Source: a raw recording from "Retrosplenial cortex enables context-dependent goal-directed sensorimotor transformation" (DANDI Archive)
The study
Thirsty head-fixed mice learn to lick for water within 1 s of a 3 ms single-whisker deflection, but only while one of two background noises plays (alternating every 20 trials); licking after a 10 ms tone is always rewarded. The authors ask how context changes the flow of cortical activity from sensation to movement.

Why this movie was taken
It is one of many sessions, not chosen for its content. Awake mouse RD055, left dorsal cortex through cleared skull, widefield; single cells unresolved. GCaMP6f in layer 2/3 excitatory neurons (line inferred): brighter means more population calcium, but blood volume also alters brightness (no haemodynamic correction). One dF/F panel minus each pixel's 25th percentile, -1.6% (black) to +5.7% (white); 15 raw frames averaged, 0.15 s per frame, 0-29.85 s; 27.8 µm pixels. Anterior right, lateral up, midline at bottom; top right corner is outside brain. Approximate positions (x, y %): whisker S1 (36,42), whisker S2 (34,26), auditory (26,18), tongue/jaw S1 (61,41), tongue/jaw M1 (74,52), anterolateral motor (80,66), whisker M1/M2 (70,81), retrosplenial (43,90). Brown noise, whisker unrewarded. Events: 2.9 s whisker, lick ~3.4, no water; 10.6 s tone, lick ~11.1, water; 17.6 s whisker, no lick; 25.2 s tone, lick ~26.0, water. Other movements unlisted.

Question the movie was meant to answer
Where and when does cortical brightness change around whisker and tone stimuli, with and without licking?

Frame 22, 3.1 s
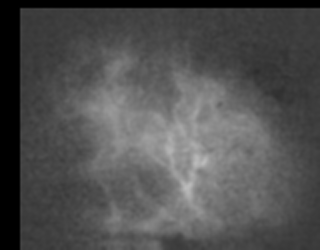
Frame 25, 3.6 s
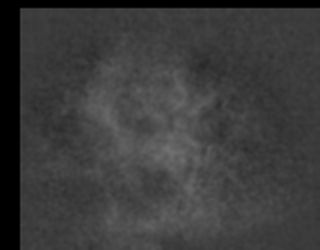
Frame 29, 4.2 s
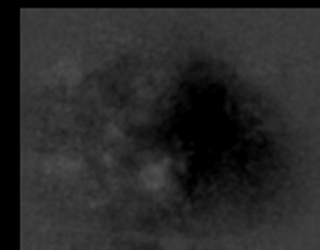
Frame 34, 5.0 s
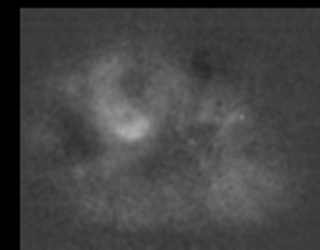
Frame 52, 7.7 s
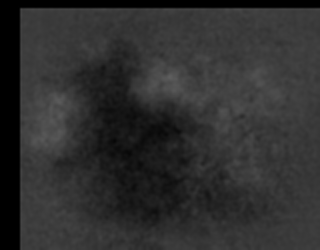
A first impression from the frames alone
Orofacial/frontal cortex was already raised before all three stimuli that led to a lick, and low before the one that did not. Seen: face or frontal cortex was raised at 2.7 s (deflection 2.9 s, lick), 10.5 s (tone 10.6 s, lick) and 24.8-25.2 s (tone 25.2 s, lick). Frontal motor cortex was low at 17.6 s (deflection, no lick). The two whisker S1 steps were about equal (0.8% and 1%). Inference: the lick decision, including the unrewarded false alarm, may depend more on frontal state before the stimulus than on the size of the sensory response. Only four trials are shown and unlisted frontal rises are common, so chance is a serious alternative. The 10.5 s rise was mainly lateral (S2 to tongue/jaw S1), so the match is not exact.

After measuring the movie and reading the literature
Cortex was brighter before licks, not specifically frontal
In this clip the mouse's face and frontal motor cortex was brighter just before the three stimuli it licked to than before the one it ignored, but with four stimuli this order arises by chance about one time in four, 6 of 11 lick trials across five calcium movies began below average, and the weak remaining link is brain-wide rather than frontal.

The tests that the claim most needs, full-session regression with jaw and whisker video, cannot be run here. Those that could be run went against its frontal part.

Seen: in the last frame before each stimulus, tongue/jaw motor cortex read 2.1, 1.0 and 1.6% before three licks and -0.3% before the one ignored deflection. This 3-of-3 order survives detrending. It is fragile: over 0.45 s the 10.6 s tone trial was below the clip median (37th percentile), and ending the 0.3-0.45 s windows one frame earlier destroys the order. Its map before that tone is central and lateral, unlike the anterior patch before 2.9 and 25.2 s; before the ignored deflection whisker cortex was low too.

Four trials cannot separate rule from luck. These areas exceed 1% in 39% of frames and in 37% away from stimuli; shifting the trial times reproduces the order one time in four.

Other movies give a mixed trend. In the one that has lick and no-lick trials of the same stimulus (RD045), the lick trial started about 1% higher. But this mouse, in another session, licked to a tone from the 3rd percentile, and 6 of 11 lick trials in five calcium movies began below their clip median. Whisker trials alone, 5 lick against 5 no-lick, favour the claim (AUC 0.84-0.88, P 0.02-0.04, uncorrected). Without the discovery clip this is 0.81, P 0.12-0.14, and three of the five licks come from one mouse. I therefore rate chance at about 50% and a weak real bias at about 40%.

That bias, if real, is not specifically frontal. Whole-cortex brightness and whisker cortex do about as well; with the whole-cortex mean removed, the face/frontal signal falls to AUC 0.51-0.60. Anterolateral cortex alone keeps 0.64-0.74, not significant. The whisker-cortex step was also larger on the lick trial, so the idea that frontal state outweighs the sensory response is not supported. Movement or arousal as cause is inferred. The GFP control varies by 0.63% SD in the same areas, within the GCaMP range, and lists no lick.

The paper reports a more open jaw before licks and pre-stimulus correlations by outcome; its imaging analyses subtract the baseline, so this amplitude is not reported in what I read. The nearest earlier result is pre-stimulus tongue/jaw motor activity predicting lick direction with small jaw movements. A visual-task study found a slight fall in baseline fluorescence before choices.

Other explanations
(a) A real but weak brain-wide pre-stimulus bias tied to posture, small movements or arousal: about 40%. For: whisker-only AUC above; whole-cortex mean AUC 0.74-0.85 and wS1 0.70-0.75, similar to the three-area mean 0.75-0.78; within-movie pairs at 0.3 s 8/8 for ALM, wS1 and the mean (shift P 0.01-0.02, uncorrected); the paper measures a more open jaw before licks. Against: not significant without the discovery clip; a tone lick from the 3rd percentile in the same mouse. Movement as cause is inferred.
(b) Frontal preparatory state outweighing the sensory step: about 6%. Tests came out against it: three-area residual after removing the whole-cortex mean AUC 0.51-0.60 (P 0.27-0.51); frontal-minus-S1 AUC 0.45-0.48; S1 step larger on the lick trial. For: ALM residual AUC reaches 0.74, P = 0.058, in 1 of 3 windows (0.70, P 0.12 without this clip); ALM raw AUC 0.76-0.84.
(c) Blood or movement artefact alone: about 4%. GFP SD in these areas is 0.63% vs 0.50-1.89% in GCaMP, so in two of five GCaMP clips the control is as variable; largest 0.45 s rise 0.89% vs 1.57-3.21%. No lick is listed in the GFP clip's three trials, so lick-linked artefact was not testable.

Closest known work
PMC6859494 (Neuron 2019; opened) is nearest: pre-stimulus tjM1 but not wS1 activity predicted lick direction and went with small jaw movements, reduced by tjM1 inactivation. Same: area, pre-stimulus window, licking to whisker stimuli. Differs: direction between left/right blocks, two-photon cells, not lick vs no lick. Left as new: only the raw pre-stimulus widefield amplitude for lick vs no lick, here unproven and not frontal-specific.
PMC13313688 (opened): same dataset; posture before licks, pre-stimulus correlations, no amplitude.
PMC7758730 (Curr Biol 2020; opened): widefield, visual choice; pre-stimulus desynchronisation was global and preceded choices and false alarms; mean baseline fluorescence slightly DEcreased before choices, opposite in sign.
PMC8285666 (opened): post-stimulus orofacial/ALM activity in hits; baseline subtracted.
PMC10102016 (opened): whisker motor cortex drives S1 before the stimulus.
PMC7901152 (opened): prestimulus spikes used as baseline in the passages read.

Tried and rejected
Frontal-minus-S1 contrast: AUC 0.45-0.48. Residual after whole-cortex regression: 0.51-0.60. ALM single frame AUC 0.83, p = 0.047, falls to 0.76, p = 0.11 at 0.45 s. Pre-stimulus rise over 0.45 s: lick trials range from 18th to 95th percentile, one no-lick at the 88th. Processing as cause: the per-pixel 25th-percentile subtraction is a constant within the clip and cannot reorder trials; 15-frame averaging cannot bring the stimulus into the frames used at 2.9, 10.6 and 17.6 s, and at 25.2 s the signal was already up at 24.75 s; detrending keeps the order. The 30 s excerpt of four trials CAN produce it, and is the main weakness. Not runnable: full-session regression, jaw/whisker covariates, blood correction. A check was empty.

